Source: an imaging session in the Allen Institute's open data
# Visual cortex keeps signalling a grating while the screen is blank

A mouse that must notice when a flashed pattern changes has a problem: between flashes there is nothing to look at. In this mouse, early in training, primary visual cortex (V1) did not go blank with the screen. About one neuron in eleven fired most strongly in the grey gap, and usually only after one particular grating. These cells look at first like the memory that the task requires. Yet they carried on unchanged when the mouse gave up working. They faded when she stood still, and shut down briefly when she braked to collect a reward. They behave more like a sensory after-effect that runs whether or not anyone uses it.

## The circuit and the experiment

Signals from the eye reach V1 through the thalamus, mainly in layer 4, and pass up to layers 2 and 3. Here 3,777 neurons were followed in a column of V1 about 400 µm wide, in eight planes at nominal depths of 41 to 277 µm. Each was imaged about 11 times a second. The calcium indicator, jGCaMP8s, was concentrated in cell bodies and expressed in excitatory and inhibitory neurons alike, so cell types cannot be told apart. Activity is given as percent change in fluorescence (ΔF/F), with zero at a cell's average on a steady grey screen.

The mouse, a five-month-old female, was at the training stage that introduces gaps between stimuli. For an hour a grating appeared for 0.25 s, followed by 0.5 s of grey. She earned water by licking when its orientation changed, which happened 279 times in 4,802 flashes; the first five changes came with free water. Five minutes of grey came before and after, and then a short film was shown ten times. She was a keen runner, moving for 81% of the task.

There were two vertical gratings and two horizontal ones, the members of each pair being half a turn apart. The cortex treated the vertical pair as fairly similar, and they are pooled here. It treated the horizontal pair, called A and B, as very different pictures.

All measurements below come from this one session. Other work is marked as such, and the proposed mechanisms were not tested.

## One neuron in eleven fires in the gap

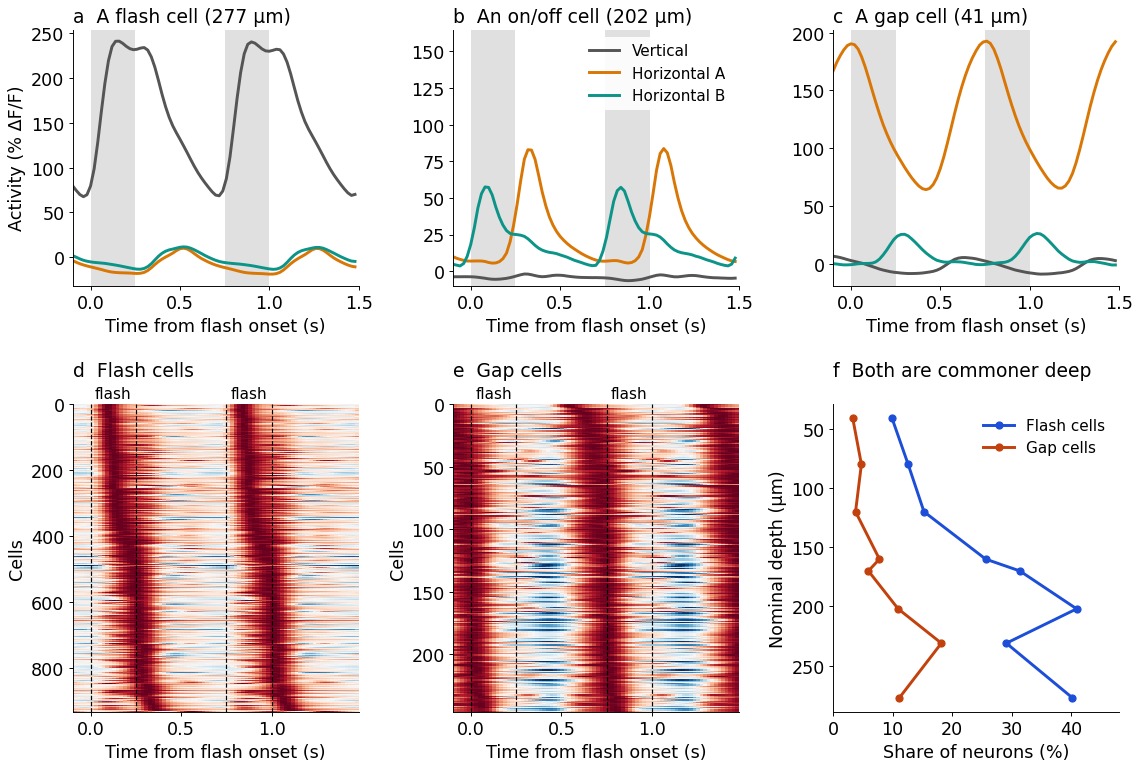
*Shading and dashed lines mark flashes. In d and e each row is one cell responding to its preferred grating, on trials not used to select it. Red is above the grey-screen level and blue below, scaled to each cell's largest response.*

Repeated flashes drove 1,032 neurons (27%) by at least 5% ΔF/F. These flash cells are the expected part of the picture. Shortly after each grating vanished, the whole column dipped: about 0.2 s into the gap, estimated firing was roughly a third of its level on steady grey.

Out of this dip rose 338 neurons (9%), the gap cells. They were more active late in the gap than during the flash, during the dip or on steady grey. Their estimated firing peaked about 0.35 s into the gap, and their fluorescence climbed until the next flash arrived. A climbing signal cannot be calcium left over from the flash. Nor did it come from the surrounding mesh of fibres, which mostly peaked with the flash. No cell qualified when flash times were scrambled, and only 51 cells belonged to both groups.

Gap cells were choosy. They reached 17% ΔF/F after their preferred grating and stayed at zero after the others, a signal as large as that of flash cells to the grating itself. Most (83%) qualified for only one of the three patterns. Across the population, activity within a single gap identified the preceding orientation, and told A from B, about 99% of the time. The most extreme cell, in the top plane, was nearly silent on steady grey and exceeded 170% ΔF/F in the gaps after A (panel c). B drew only a small response from it, around the end of the flash.

Both groups were commoner at depth. Gap cells made up 4% of neurons at 80–120 µm and 14% at 202–277 µm, with a peak of 18% at 231 µm. Flash cells rose from 14% to 36%. The gradient held among cells of similar recording noise, and it agrees with a known rise in responsiveness toward layer 4 (O'Herron et al., 2020, eNeuro).

Other work offers two precedents. In this task, inhibitory VIP neurons ramp up between familiar images (Garrett et al., 2020, eLife). Some gap cells may be of that type, but the depth and sharp selectivity of the group suggest that many are not. Very brief gratings also evoke a delayed, orientation-selective second response in untrained mice (Funayama et al., 2015, PLoS Biology). That is the closer match, although its field potential was not evident after flashes longer than 200 ms, and these lasted 250 ms.

## The after-signal partly resembles a negative image

Gratings A and B share an orientation, yet 82% of the flash cells that preferred horizontal responded at least twice as strongly to one as to the other. Among gap cells that preferred horizontal, the share was 92%. The corresponding shares for the vertical pair were 30% and 28%. The likely reason is that turning the horizontal grating over swapped its light and dark bars in this part of the visual field. If so, the gap signal preserves where the bars were, as well as their tilt.

One set of cells supports that reading directly. Of 392 neurons that jumped when one horizontal grating disappeared, 66% also jumped when the other appeared (panel b above). Only 10% responded to the appearance of the same grating, about the rate among all neurons. This is the textbook behaviour of a simple cell, for which removing a dark bar resembles adding a light one. These on/off cells made up 12–14% of neurons at 170–202 µm, but only 1–3% at 120 µm and above. They were largely separate from the slower gap cells.

Gap cells leaned the same way. Among 257 that fired after just one horizontal grating, 71% responded more to the first flash of the opposite grating than to the first flash of their own. Their own grating pushed them down (−2% ΔF/F). The opposite one lifted the average (+3%), although the typical cell stayed near zero.

A negative afterimage would produce this pattern. Retinal cells are known to rebound when a stimulus is removed (discussed by Dong et al., 2017, Scientific Reports), and the cortex could simply be viewing that rebound. The fit is incomplete, however. The real opposite grating drove gap cells only about a fifth as strongly as the gap did, and just 16% of the horizontal gap cells counted as flash cells for it. My guess is that these neurons favour faint, slowly developing input and are inhibited by the abrupt arrival of a strong pattern. A rebound generated in the thalamus or cortex would also fit.

## Gap cells switch quickly, but a faint trace lingers

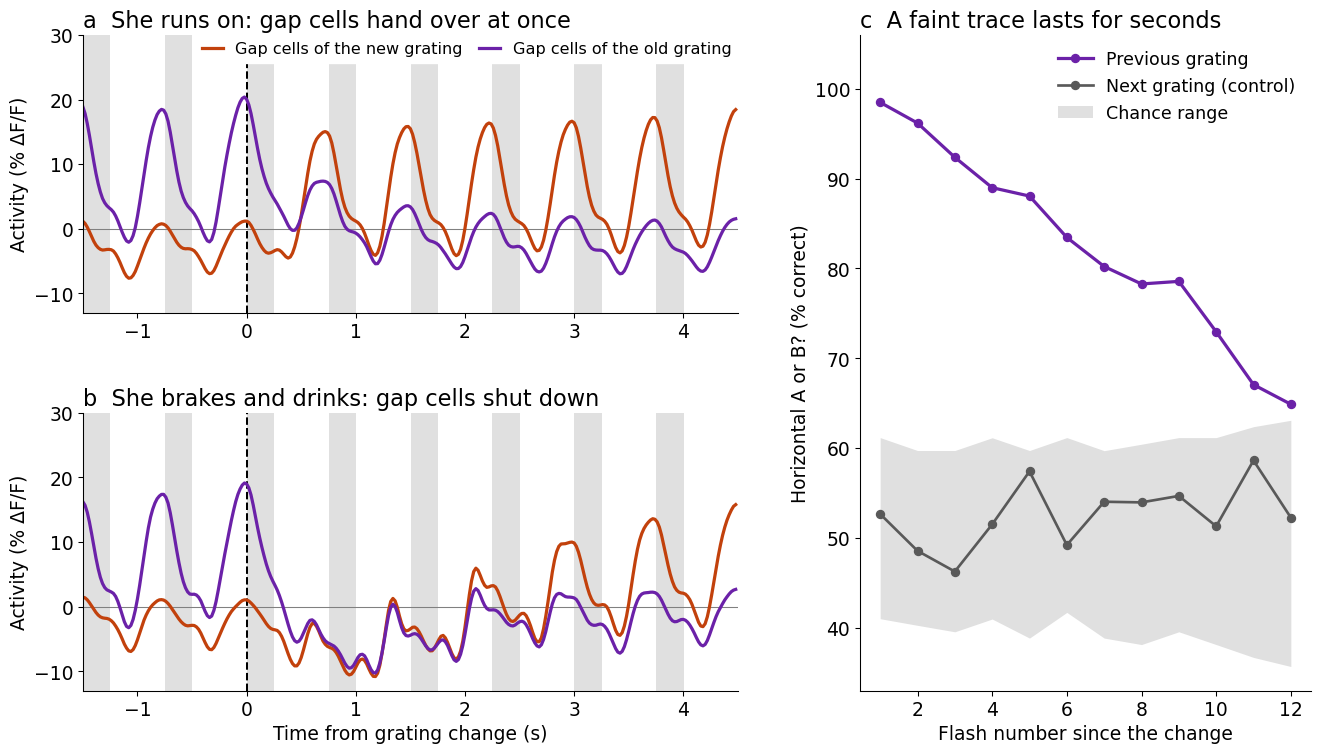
*a: 79 changes through which the mouse kept running, after she had quit the task. b: the 48 changes she reported while working. Flashes are shaded. c: how well activity during a run of vertical flashes reveals which horizontal grating came before.*

Gap cells needed no repetition to get going. When the mouse ran through a change, cells for the new grating reached 84% of their eventual level in the very first gap. Cells for the old grating fell to less than half.

When she reported a change, braking and drinking, both sets shut down (panel b). Their preference for their own grating fell from 18% ΔF/F to 1–2% for two gaps, and took about four seconds to recover. The loss was as deep when she slowed without stopping. Unrewarded licks, and braking without a lick, each weakened the signal for about one gap. A brief shift in cortical state could be responsible, as could a movement of the eyes, which were not examined.

The old grating was not wholly erased by a change. During a run of vertical flashes, the population still revealed whether the previous grating had been A or B. On held-out trials the answer was right 96% of the time at the second flash and 84% at the sixth. It was still 73% at the tenth, nearly seven seconds after the change. The same test for the grating that would come next stayed at chance, which rules out slow drift. The mouse ran somewhat faster after A, but the trace survived when only running periods were used.

Gap cells carried part of this trace. Over the fourth to ninth flashes they were 1.4% ΔF/F more active if their own grating had come before. The difference shrank to 0.4% in each dip and grew again in each gap, which lingering calcium would not do. Flash cells as a group showed no such bias (0.1%). Yet the trace was widespread: it could be read about as well without the gap cells, and as well during the flashes as between them.

The simplest explanation is a slowly recovering adaptation somewhere along the visual pathway, which colours both the new flashes and the gaps. The task never asks the mouse to tell A from B, so the circuit retains a detail that earns her nothing.

## In stillness the flashes set the column ringing

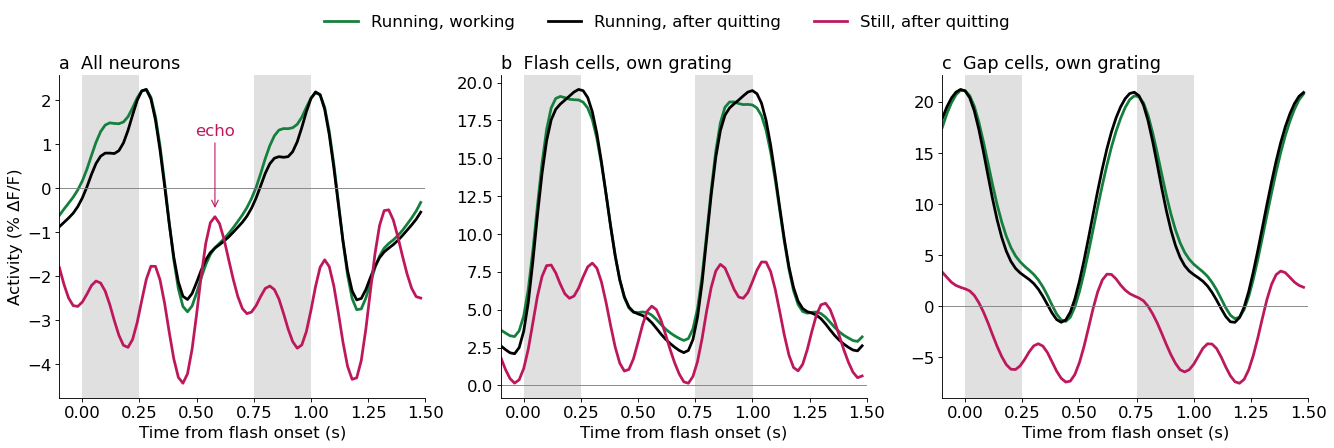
*Average activity over two flash cycles, with flashes shaded. The two running traces nearly coincide, although the mouse was doing the task in only one of them.*

The mouse was motionless for 370 flashes, spread over 52 pauses, nearly all in the later part of the hour. In these pauses the column produced three peaks per cycle, a 4 Hz rhythm, about 0.06, 0.30 and 0.58 s after flash onset. The first two follow the grating's appearance and disappearance. The third, the echo, follows no new event on the screen, and yet it was the highest of the three. During running the column rebounded from its dip at the same moment, but then kept climbing.

The echo stood 2.5% ΔF/F above the troughs on either side, against 0.2% during running in the same part of the session. It also appeared when the working mouse slowed to lick (2.1%), so it is unlikely to be mere drowsiness, although arousal was not measured. The rhythm was nearly twice as large in cell bodies as in the tissue around them. It reached 80 µm about 20 ms later than 231 µm, although those planes were scanned together, which argues against a simple movement of the brain.

Stillness also weakened the message. The difference between preferred and other gratings fell from 19% to 6% ΔF/F in gap cells, and from 17% to 10% in flash cells. This does not show that gap signals are especially fragile, because those cells were identified mostly during running. Across all neurons, flash and gap signals each shrank by about 40%, and both still identified the grating almost perfectly.

The effect resembled a switch more than a speedometer. Away from licks, gap-cell selectivity stayed at 18–20% ΔF/F from slow shuffling, under 10 cm/s, to sprints above 50 cm/s.

Visually evoked rhythms near 5 Hz are known in mouse V1. They have been linked to familiar stimuli and are stronger in immobile animals (discussed by Gao et al., 2021, Journal of Neuroscience). The exact frequency here probably comes from the task, since a 250 ms flash is one cycle at 4 Hz and the gap is two. The ringing is not only a product of that timing: stillness tripled power in the 3–5 Hz band during the film as well as during the gratings, but raised it only 1.3-fold on steady grey. In the film, which offered only about a minute of stillness, the rhythm was nearer 3 Hz. My guess is that the resting circuit, perhaps a loop between cortex and thalamus, is a loosely tuned resonator that the flashes pull to their own beat.

## Quitting the task changes little in V1

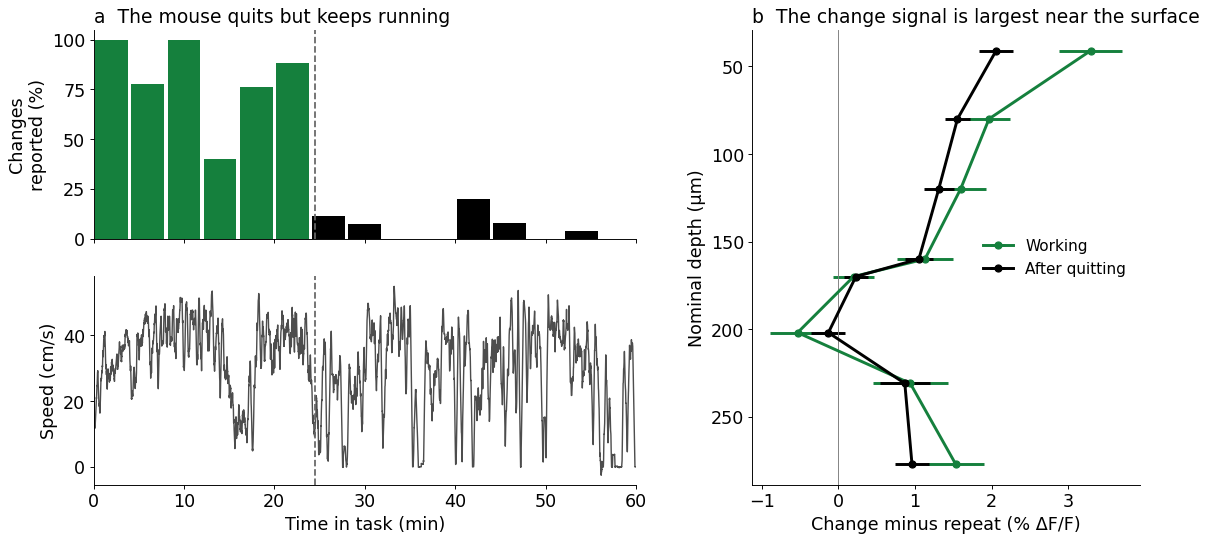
*The dashed line marks the point at which the mouse quit. The right panel uses changes that she approached at a run; bars are standard errors.*

For the first 24 minutes the mouse reported 48 of 63 changes (76%), while also licking at 22% of unchanged flashes. Then she quit abruptly, and reported only 11 of the remaining 211 (5%). Because she went on running for most of the time, the session separates doing the task from moving, though not from the passage of time.

With running matched, selective responses to repeated flashes hardly noticed. The preference of flash cells for their own grating measured 16.8% ΔF/F while she worked and 17.1% afterwards. For gap cells the values were 18.7% and 19.4%. Gap activity is therefore unlikely to reflect effortful remembering or the expectation of water.

The early response to each flash, averaged over all neurons, was about 0.7% ΔF/F higher during work, but most of that excess had faded well before she quit. A change could be told from the preceding flash about nine times in ten in both periods. V1 kept supplying the evidence, and the failure to act on it probably arose elsewhere. Her motivation may have waned, although she had drunk less than 0.4 ml.

## Change is marked most strongly near the surface

A new grating is usually expected to evoke more activity than a repeated one. Among cells driven by new or repeated gratings, the typical one fired about 30% more to the change. Only 223 neurons (6%) were clearly boosted individually, and the average boost depended strongly on depth (right panel above).

It was 2.3% ΔF/F at 41 µm and 1.4% at 80–120 µm, where the typical driven cell doubled its firing. It was absent at 170–202 µm (−0.1%) and returned to 1.0% in the two deepest planes. The superficial planes, with the fewest cells driven by repeated flashes, thus reacted most to a change. The same profile appeared when the mouse ran straight through the change without licking, so it does not depend on braking or reward.

The top plane, which held only 91 cells, hinted at a larger boost during work than afterwards (3.3% against 2.1%). This could reflect feedback arriving in layer 1. But the working mouse also braked hard at changes, and saw about twice as many repeats before each one, so the cause is uncertain.

The planes with no boost were those richest in on/off simple cells, but they were not indifferent to repetition. About 30% of the driven cells there fired at least 1.5 times as much to a change, and as many favoured the repeat by the same margin. Adaptation may dominate near the surface, and be balanced at this depth by responses that build up over repeats.

## Suppressed cells and silent cells

With the mouse running, mean activity during the gratings was about the same as on steady grey. The gratings mainly changed which cells were active, and when. In 201 neurons (5%) the signal was lower during the task than in both grey periods, falling on average to about a third. Forty passed a stricter test of suppression by every grating. The most striking, at 80 µm, was vigorously active on grey, fell to a tenth of that level for the whole hour, and resumed afterwards.

Only seven of the 201 were gap cells. Liking a blank screen and firing in the blank after a grating are thus different properties. The suppressed cells are probably held down by inhibition that any strong pattern recruits, and half a second of grey is too short to free them.

Nearly two-thirds of all neurons were neither flash cells nor gap cells, but few of these were blind. About three-quarters of them followed the film repeatably, as did 80% of the whole population. Only 6% of neurons showed no clear drive, suppression, grating preference or film response. They made up 12% of cells at 80–120 µm and 2% at 202–277 µm. Their signals were weak, so some may simply have been poorly seen. Most neurons that seemed idle in the task were probably waiting for a picture that two orientations could not supply.

